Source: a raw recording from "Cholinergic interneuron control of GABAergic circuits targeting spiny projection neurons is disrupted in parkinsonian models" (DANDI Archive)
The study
The authors ask how striatal cholinergic interneurons act through GABAergic interneurons on spiny projection neurons, and compare healthy mice with Parkinson's disease models.

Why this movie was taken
It is one of many repeated trials imaging electrically evoked acetylcholine release in control and model mice. This one is from a male C57BL/6 control (mouse 2, slice 3, field 3, trial 3); the caption names no drug. A 280 µm sagittal slice of striatum is imaged live by two-photon (920 nm) with GRAB-ACh3.0, a membrane sensor that brightens when it binds extracellular acetylcholine. Left: fluorescence, fixed contrast. Right: dF/F against the 3 s before the pulse, from -20% (black) to +150% (white), more heavily smoothed. The field is a disc 50 µm across (about 0.13 µm per displayed pixel); black corners and central dot are unscanned. The clip runs 0 to 8.22 s in 161 frames, about 0.05 s apart. One electrical pulse is logged at 4.95 s, from a bipolar electrode outside the field. Three-frame smoothing slightly blurs timing; fine flicker is photon noise. Motion and bleaching are uncorrected; the picture may be rotated or mirrored. No cells are labelled.

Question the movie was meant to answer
Does the acetylcholine sensor signal change around a single electrical pulse, and if so when, where and for how long?

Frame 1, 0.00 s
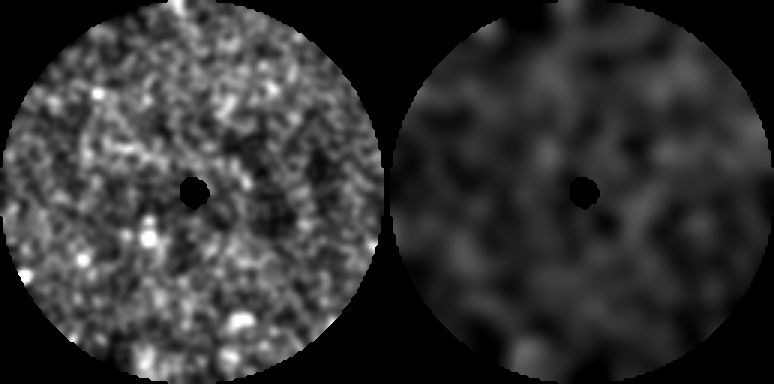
The tissue is striatal neuropil, a dense weave of spiny projection neuron dendrites, glial processes and axons. It includes the arbors of cholinergic interneurons, which are only about 2% of striatal neurons but arborize densely (PMC11976267) and supply most of the local acetylcholine. In slices these cells commonly fire spontaneously. Their varicosities release acetylcholine, which acts on nicotinic receptors, including those on GABAergic interneurons, and on muscarinic receptors, until acetylcholinesterase rapidly hydrolyses it. GRAB-ACh3.0, built on a muscarinic receptor, reports the transmitter reaching sensor-bearing membranes, not the firing or the release sites themselves. The coming pulse will probably excite cholinergic axons directly, and could also recruit them through other inputs, testing how much acetylcholine a near-synchronous volley releases and how quickly it clears.

For now the slice is unstimulated, nearly 5 s before the pulse. Sensor-bearing membrane forms a fine mesh around darker gaps a few micrometres wide, which may be cell bodies, large processes or vessels lacking sensor. The few bright spots could be sensor-rich membrane or autofluorescent material. Average dF/F is about 7% above its later reference, a broad offset that could be sensor not yet bleached or a higher early tone; it is not a release event. The weak patches on top of it cannot be told from photon noise in one frame. Because dF/F is relative, a steady acetylcholine tone would be hidden in the baseline.

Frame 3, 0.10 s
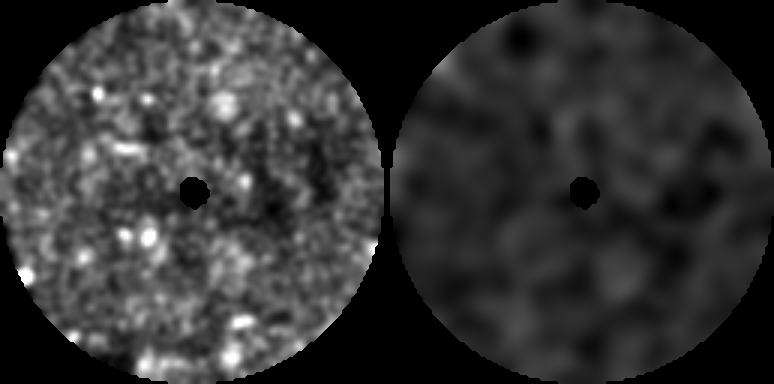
The striatal neuropil shows no resolvable change in acetylcholine over this tenth of a second, still well before the pulse. The faint dF/F patches reshuffle from one frame to the next, and the strongest small one, to one side of the field's centre, has largely faded 0.05 s later. In other work, GRAB-ACh3.0 signals take hundreds of milliseconds or longer to decay, so acetylcholine-bound sensor should outlast that; photon noise is the likelier source.

The brightest spots and several of the dark gaps stay in place, so they are fixed tissue structure rather than release events, and the slice is holding reasonably still. Cholinergic interneurons may still be firing spontaneously: asynchronous release from single varicosities, cut short by acetylcholinesterase, could be too small to see here, so a flat signal does not mean the axons are silent.

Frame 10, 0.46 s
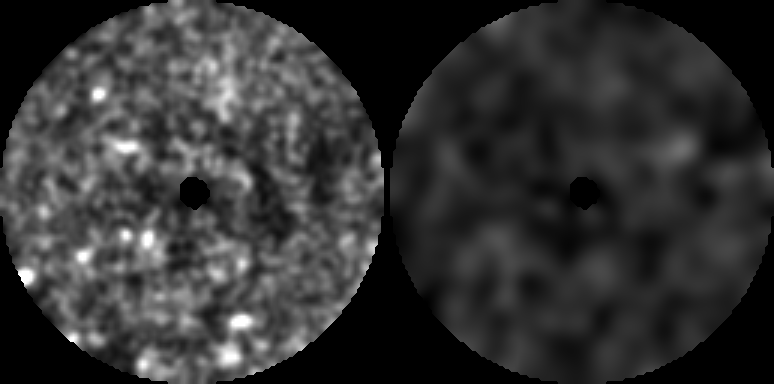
The striatal neuropil still shows no acetylcholine transient, as expected more than 4 s before the pulse. Average dF/F holds about 7% above its later reference, with no shared rise and decay. One small patch beside a sensor-poor gap strengthens from about 0.36 to 0.46 s. A few varicosities firing together could produce a local rise like this, but the patch is weak and changes position slightly between frames. Three-frame smoothing can also stretch photon noise over this time, and dF/F exaggerates noise where baseline fluorescence is low. Only persistence followed by a decay would favour real transmitter.

Several small bright points fade or blur while others keep their place and brightness. Acetylcholine leaving the sensor is an unlikely cause, since a drop in tone should dim the neighbouring mesh together, not single points. Photon noise is enough to explain it, and the persisting spots and gaps show the slice holding its position.

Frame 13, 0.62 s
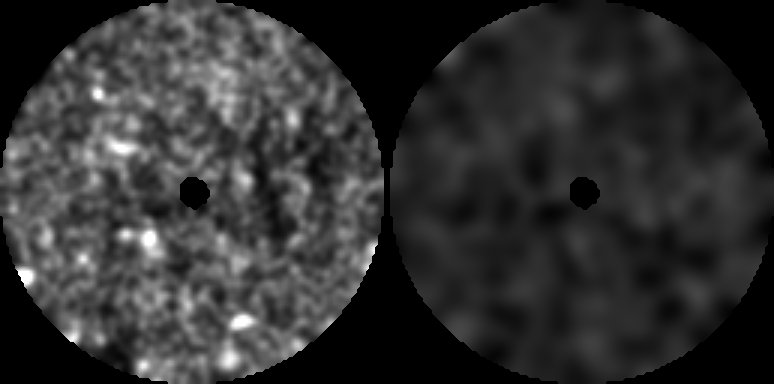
The striatal neuropil remains unstimulated, with no release event. The small patch beside the sensor-poor gap, left open as possible local release, weakens by 0.51 s and is gone by 0.57 s, without spreading into neighbouring neuropil. Free acetylcholine can be hydrolysed within milliseconds, but the sensor lets go of it more slowly, so real binding should probably have left a longer, smoother tail. This favours photon noise, though a very small release event cannot be excluded.

Beneath the flicker, average fluorescence slips by about 2% from 0.46 to 0.62 s. The fall is broad rather than local, so it could be sensor bleaching or slowly falling tone, and dF/F alone cannot separate them. The dark dF/F patches are a different matter: they shift from frame to frame, so they do not mark a local loss of acetylcholine. Most of the brightest spots persist and the elongated sensor-poor gap stays in place, which fits fixed tissue structure.

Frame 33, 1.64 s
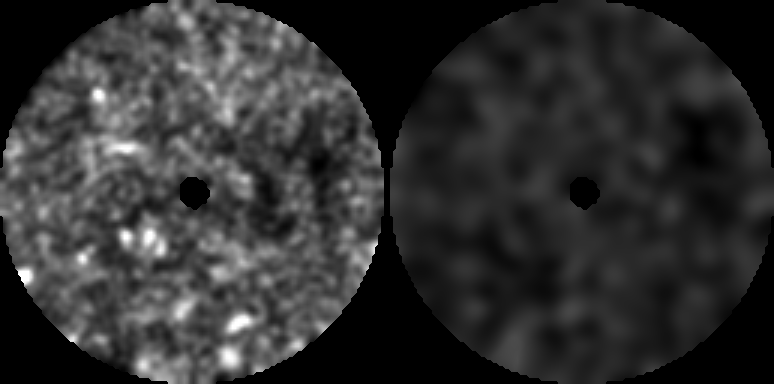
The striatal neuropil goes another second without a resolvable acetylcholine transient. Cholinergic interneurons in slices fire spontaneously at about 2 per second (PMC4801847), so a cell with axon here would probably have fired at least once. The field nevertheless shows no shared rise and decay, so any spontaneous release is probably too small, too scattered in time or too blended into a steady tone to stand out. A curved dF/F band at 0.77 s is gone by 0.98 s, and the dark patch now near the sensor-poor gaps was absent at 1.49 s. Neither is convincing as release or as a pause in it, especially since dF/F is least reliable where there is little sensor.

The whole field is running down slowly: average dF/F was about 7% above its reference at the start and is now near 3-4%. The fall is gradual and shared across the neuropil while the main bright spots and gaps keep their places. Sensor bleaching under the laser is the likeliest cause; falling cholinergic tone would look the same here.

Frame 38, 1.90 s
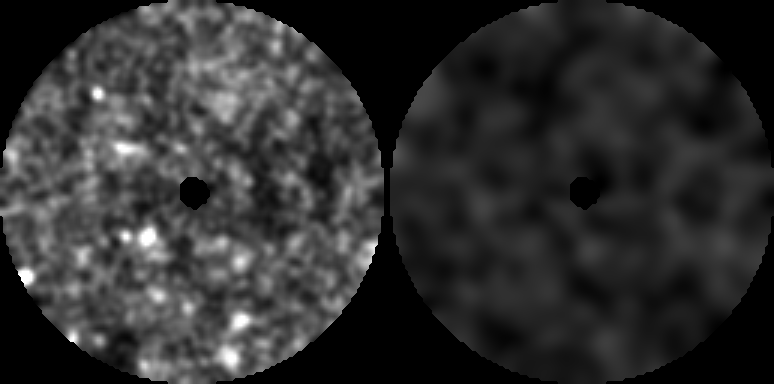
The striatal neuropil stays at rest, with no acetylcholine transient across this quarter second. The dark patch near the sensor-poor gaps has largely broken up within 0.05 s, too briefly for an interneuron pause, since lost tone should lower the signal more widely and recover gradually. Faint elongated dF/F bands beside the gaps at 1.70-1.75 s soon lose their shape. They could suggest release along a process, but noise where sensor is scarce is likelier. A small patch of mesh on the other side of the field's centre brightens around 1.75-1.80 s and then softens, with hardly any matching dF/F rise, so it is not convincing release either.

The 3 s reference period begins at about 1.95 s. Its average is zero by construction, but the neuropil enters it still about 2-3% above zero, because fluorescence is running down slowly. Spontaneous release would have to appear as a shared rise and decay on top of that slope. Any steady cholinergic tone remains hidden.

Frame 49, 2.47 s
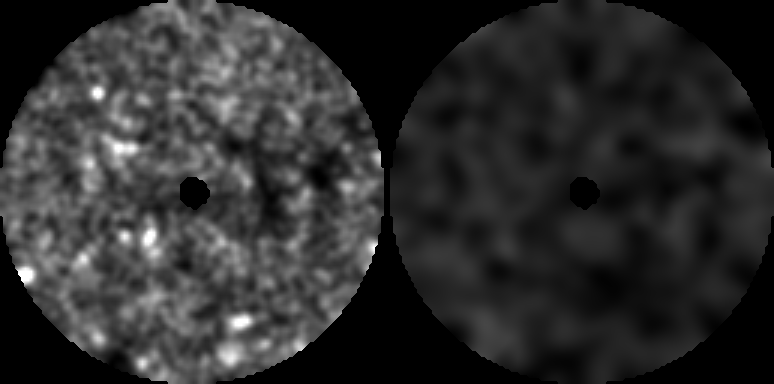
The striatal neuropil stays in its unstimulated state through the first half second of the reference period, with no shared acetylcholine rise and decay. Any spontaneous interneuron firing is therefore still too weak or scattered to resolve here, and this stretch contributes no obvious release event to the baseline.

The most release-like change is a small dF/F rise at the field's centre around 2.11-2.16 s, almost gone by 2.26 s. A few cholinergic varicosities could raise acetylcholine this locally, but the patch neither spreads nor leaves a clear tail. It also borders the unscanned dot, where smoothing has fewer pixels to average, so noise is likelier. A dark patch across the dot at 2.11 s is just as brief and no better evidence of falling tone.

The sensor-poor gaps look sharper at some moments, while the main bright spots keep their places. That fits fixed tissue seen through noise or slight focus change, rather than membrane gaining or losing bound acetylcholine.

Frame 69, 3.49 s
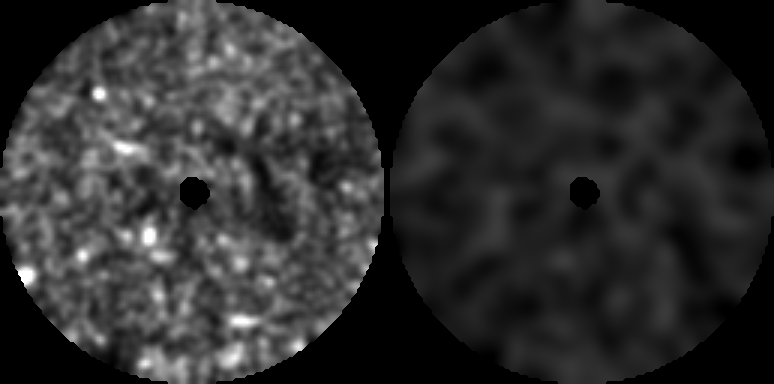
The striatal neuropil stays at rest for another second, with no shared rise and decay of acetylcholine as the pulse approaches. The two small dF/F rises near the sensor-poor gaps at 2.98 s are gone by 3.13 s, and a dark patch beside the central dot at 3.13 s does not hold its place at 3.34 s. Acetylcholine bound to the sensor should probably have faded more gradually, so noise remains the better reading. The oblique dark band near the elongated gap at 3.49 s is new, but one frame beside sensor-poor tissue is weak evidence of falling tone.

This quiet stretch matters for the coming response. In other work, recent acetylcholine release depresses the next release, partly through muscarinic autoreceptors on cholinergic terminals. No large synchronous volley is visible here to cause that, although ongoing scattered firing could still keep the terminals partly inhibited without showing.

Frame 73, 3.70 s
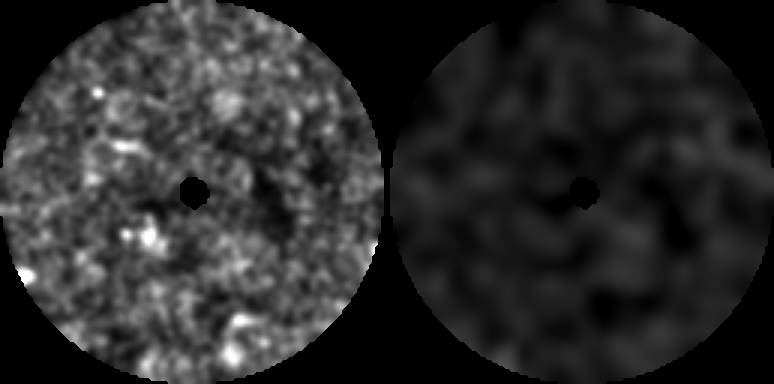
The striatal neuropil remains unstimulated, with no field-wide acetylcholine rise. A small dF/F patch just beyond the elongated sensor-poor gap appears at 3.54 s, is clearest around 3.60-3.65 s and has mostly faded by 3.70 s. That is about as long as three-frame smoothing would stretch one noisy sample, and it does not spread, so it is weak evidence for release from a few varicosities.

The dark dF/F band at 3.49 s softens, then returns and deepens near the gap by 3.65-3.70 s. Falling cholinergic tone should not follow one gap so closely. The sensor-poor tissue as a whole has not darkened relative to the mesh beyond its usual flicker, so the band does not mark a real loss of signal there. Few sensor photons come from this tissue, so small count fluctuations become large dF/F swings, and noise is a sufficient explanation. The field's average dips by about 1-2% at 3.65-3.70 s, no more than its usual frame-to-frame variation.

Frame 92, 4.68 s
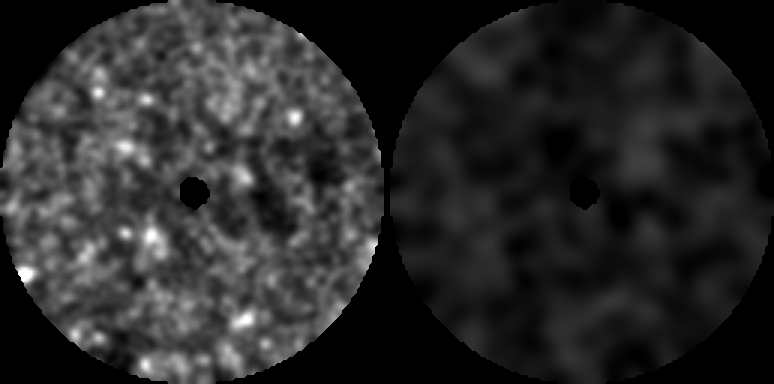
The striatal neuropil reaches the last 0.3 s before the pulse with no field-wide acetylcholine rise. If any cholinergic interneurons with axon here fired during this second, they did not release together strongly enough to stand out. No large volley is visible in the preceding 4.7 s, so the terminals have probably not been strongly depressed by recent synchronous release, although scattered firing could still engage their autoreceptors.

Average dF/F has slipped to about 3% below its reference, continuing the slow run-down since the start. The reading just before the pulse is therefore slightly below zero, and any response should be judged from this level. The dark dF/F band along the elongated sensor-poor gap is gone by 3.85 s, when a faint bright curve borders the gap instead, and that curve is lost by 4.01 s. This quick reversal argues against falling cholinergic tone and fits noise. The soft dF/F patch now beside the gap is new since 4.52 s and no stronger than earlier flicker, so it is not convincing release.

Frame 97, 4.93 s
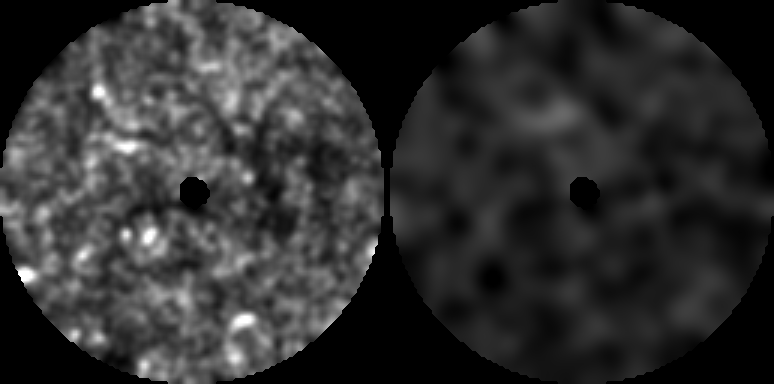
The striatal neuropil ends its unstimulated period and shows the first sign of evoked acetylcholine. Through 4.88 s average fluorescence is flat, and the soft dF/F patch beside the elongated gap fades by about 4.78 s, too soon for a convincing release event. In the frame labelled 0.02 s before the logged pulse, the field average then steps up by about 5%, some six times its usual flicker. The three-frame smoothing mixes a quarter of the next frame into this one, so the step most likely comes from just after the pulse, not from release that anticipates it.

The lift is strongest in a curved patch on one side of the centre, which reaches about 30% dF/F, roughly six times the flicker of that spot. Its faint trace at 4.88 s is no stronger than earlier flicker. Cholinergic varicosities there may be dense or strongly recruited, or sensor may be plentiful. One bright spot near the sensor-poor gaps fades by 4.83 s while others stay in place, which noise can explain.

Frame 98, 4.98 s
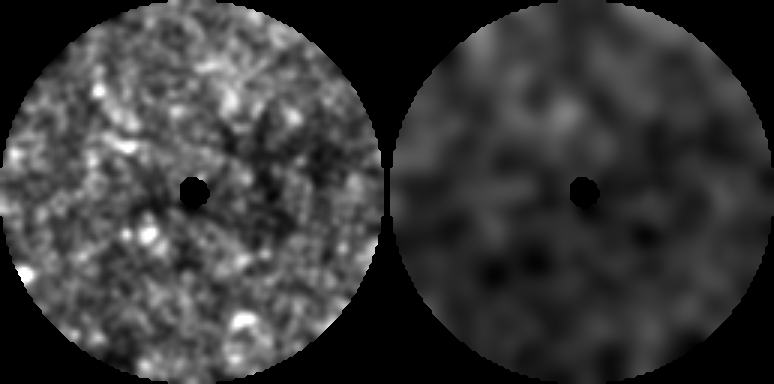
The pulse has just passed, and the striatal neuropil is filling with evoked acetylcholine. About 0.03 s after the logged time, average fluorescence is about 15% above its level just before the pulse, far outside the flicker of about 1%. Cholinergic axons excited directly conduct and release within milliseconds, so this speed fits a synchronous volley from many varicosities. Recruitment through local glutamatergic inputs could add to it, and the movie does not separate the two.

About half of the field now exceeds 10% dF/F, against well under a tenth just before the pulse. The rise is uneven. The half of the field containing the curved patch gains about 22%, and the patch itself has sharpened into a spot above 40%; neuropil beyond the sensor-poor gaps gains about 14%, and most of the opposite half about 7%. Differences in axon recruitment, varicosity density or the share of light that comes from sensor could each produce this. Sites are scanned at different moments within a frame, so it cannot be read as a spreading wave.

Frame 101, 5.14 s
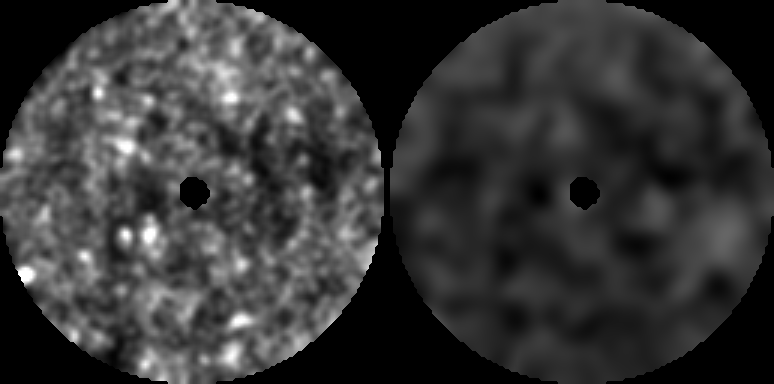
The striatal neuropil reaches the peak of an evoked acetylcholine transient and begins to clear it. Average fluorescence tops out at 5.03 s, about 18% above its level just before the pulse, and has fallen to about 12% by 5.14 s. Such a fast rise followed by immediate decay fits one brief volley from cholinergic axons. Acetylcholinesterase and diffusion then probably remove the transmitter faster than the sensor releases it; in other striatal slices, blocking the enzyme prolongs this sensor's response to a single pulse (PMC13449880).

The response is broad but uneven. At its peak about 60% of the field exceeds 10% dF/F. The half containing the early curved patch rises by about 24%, the opposite half by only about 10%, and neuropil beyond the sensor-poor gaps, toward the field's edge, peaks about one frame later at roughly 26%. A patch in that last region reaches 40% or more and holds through 5.14 s, too strong and lasting for noise. The sensor-poor gaps themselves hardly rise above their own flicker, as expected where little sensor-bearing membrane lies.

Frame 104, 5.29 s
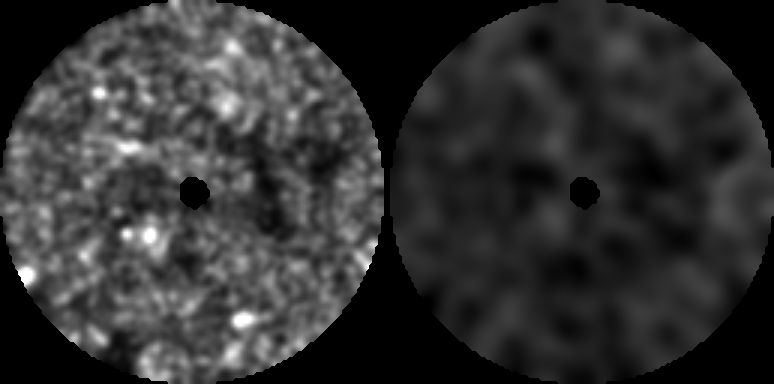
The striatal neuropil continues to clear the evoked acetylcholine. Average fluorescence falls smoothly from about 11% above its pre-pulse level at 5.19 s to about 7% at 5.29 s, so it has lost more than half of its peak within about 0.25 s. Hydrolysis by acetylcholinesterase should take only milliseconds once release stops, so this slower decline probably reflects transmitter lingering and diffusing in the tissue together with slow unbinding from the sensor.

The unevenness persists while the signal shrinks: the half of the field that responded more strongly is still about twice as high as the opposite half, so the pattern belongs to the tissue or to the recruited axons and not to a passing flicker. The patch near the field's edge, beyond the sensor-poor gaps, is compact at 5.19 s, weaker at 5.24 s and only a faint arc at 5.29 s, which is the fading tail expected of bound sensor.

The elongated gap looks dark by 5.24 s mainly because the mesh around it is still raised.

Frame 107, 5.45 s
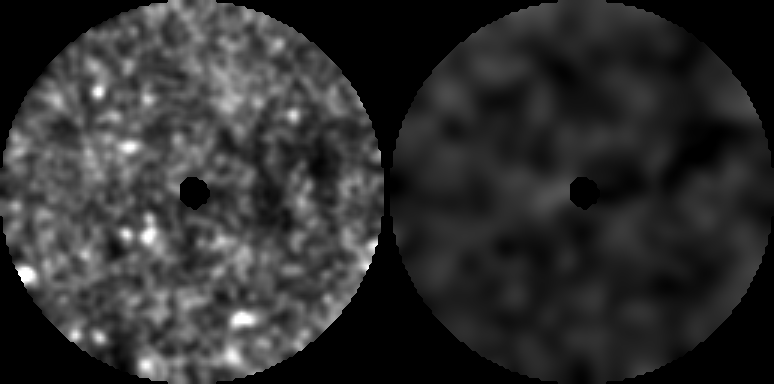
The striatal neuropil is in the late tail of its acetylcholine response half a second after the pulse. Average fluorescence is still about 5% above its pre-pulse level at 5.34-5.45 s, several times its flicker, and the decline has slowed. This fits the last bound sensor letting go of acetylcholine, perhaps with a little transmitter still lingering. The arc near the field's edge is faint at 5.34 s and lost by 5.39 s, so the local hot spots have merged into a weak, general elevation.

An oblique dark dF/F band forms across the sensor-poor gaps from 5.34 s and reaches from the central dot toward the edge by 5.45 s. Cholinergic interneurons can pause after stimulation, but acetylcholine loss should lower the signal more widely, not in a narrow strip where dF/F is least reliable, and the surrounding neuropil is still raised. The patch strengthening on the dot's other side since 5.39 s borders unscanned pixels and is isolated. Noise is the likeliest cause of both.

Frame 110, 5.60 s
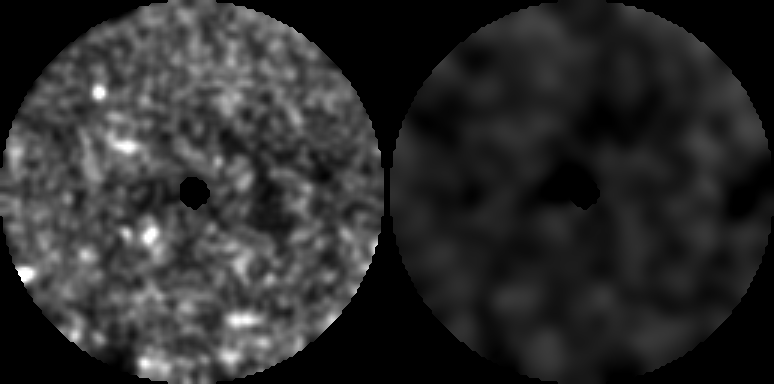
The striatal neuropil is almost back at rest 0.65 s after the pulse. Average fluorescence falls from about 4% above its pre-pulse level at 5.50 s to about 2% at 5.60 s, close to the size of ordinary flicker, so nearly all the acetylcholine bound to the sensor has been released. The fall continues the earlier decay smoothly, with no second rise that would point to delayed release or rebound firing.

The patch beside the central dot, left open at 5.45 s, is weaker at 5.50 s and replaced by a dark one by 5.55 s, so it was not lasting release. A rise at the field's edge at 5.50 s also fades quickly. The oblique dark band breaks up by 5.50 s, which weakens a cholinergic pause as its cause. New dark patches beside the dot and near the sensor-poor gaps deepen through 5.60 s, but the average is still slightly above its pre-pulse level, so they do not amount to a shared fall in tone. Noise beside the unscanned dot and where sensor is scarce is likelier.

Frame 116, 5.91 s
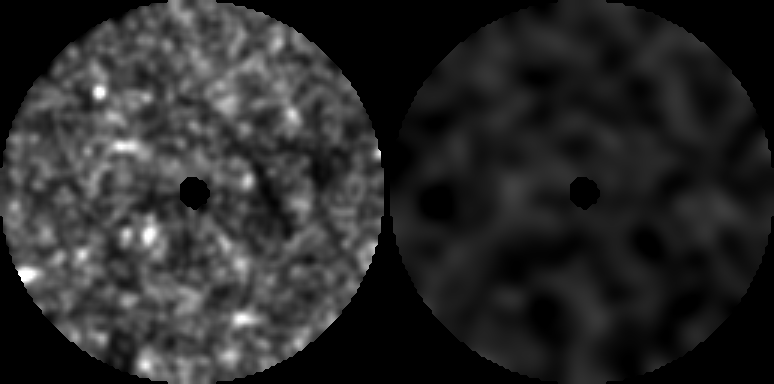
The striatal neuropil has completed its acetylcholine response. Average fluorescence rejoins its pre-pulse level by about 5.65-5.70 s, roughly 0.7 s after the pulse, and stays there through 5.91 s. It settles at, not clearly below, the slow run-down line extended from before the pulse, so there is no resolvable fall and recovery that would mark a cholinergic pause followed by rebound. A pause of ordinary tone could still be too small for the sensor to show.

The dark patch beside the central dot shrinks by 5.70 s, reappears on the dot's other side by 5.81 s and is gone by 5.86 s. Lost tone should not switch sides this way, so noise beside the unscanned dot is the better reading. A broad, soft dF/F patch nearby at 5.75 s narrows by 5.81 s and then loses its shape, without the decaying tail that the evoked signal has just shown. The dark patches scattered across the neuropil at 5.91 s are separate and no more coherent than earlier flicker.

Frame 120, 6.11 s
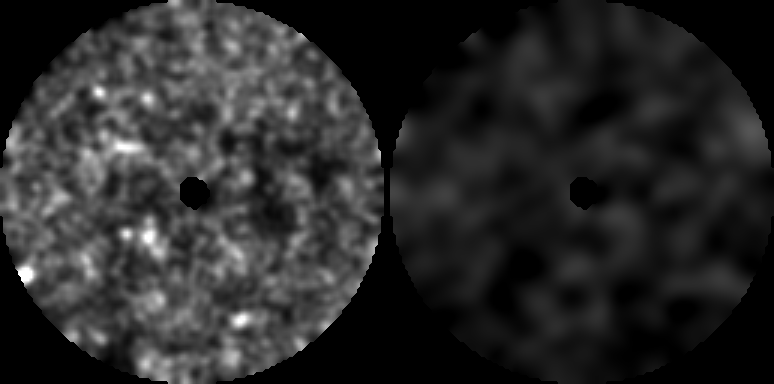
The striatal neuropil passes 1.1 s after the pulse back at its unstimulated level, with no second acetylcholine rise and no widespread fall. The evoked signal has left no measurable tail, which fits complete clearance by acetylcholinesterase and diffusion followed by unbinding from the sensor.

The scattered dark patches at 5.91 s soften or move by 6.01 s, again unlike a cholinergic pause, which should lower tone together and recover gradually. A small rise between the central dot and the sensor-poor gaps is clearest at 6.01 s and lost by 6.11 s, too brief to be convincing release. Another rise at the field's edge beyond the gaps strengthens from 6.06 s; its persistence is untested, and a link to the pulse would be hard to argue this late.

The elongated gap loses its sharp outline by 6.11 s and one bright spot dims as a neighbour appears, while most others hold. Photon noise explains this better than acetylcholine unbinding.

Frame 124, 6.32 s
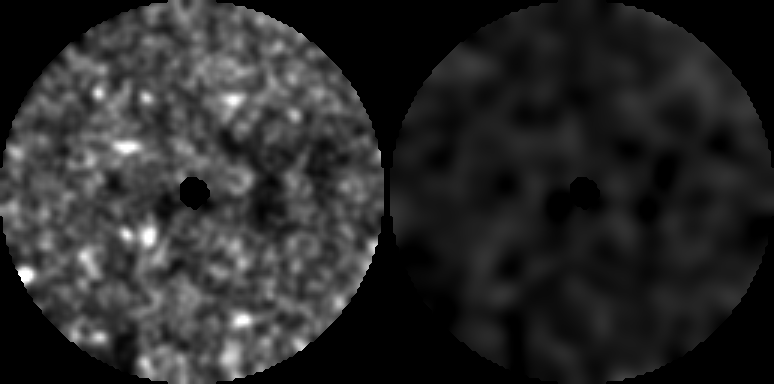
The striatal neuropil remains at baseline almost 1.4 s after the pulse, with no shared acetylcholine rise or fall. The edge patch left open at 6.11 s holds through 6.17 s, fades by 6.22 s and is essentially gone by 6.27 s. It lasted little longer than smoothed noise and did not spread, so it is poor evidence for release from a few varicosities. A rise between the central dot and the sensor-poor gaps at 6.17-6.22 s disappears just as quickly.

Small dark dF/F patches form along the gaps from 6.27 s as the elongated gap sharpens again in raw fluorescence. A cholinergic pause should lower tone in the surrounding mesh too, and it does not. One spot in the mesh near the gaps brightens from 6.22 to 6.32 s with little matching dF/F rise, while most other bright spots hold. Noise, largest where sensor is scarce, fits these changes better than acetylcholine binding or unbinding.

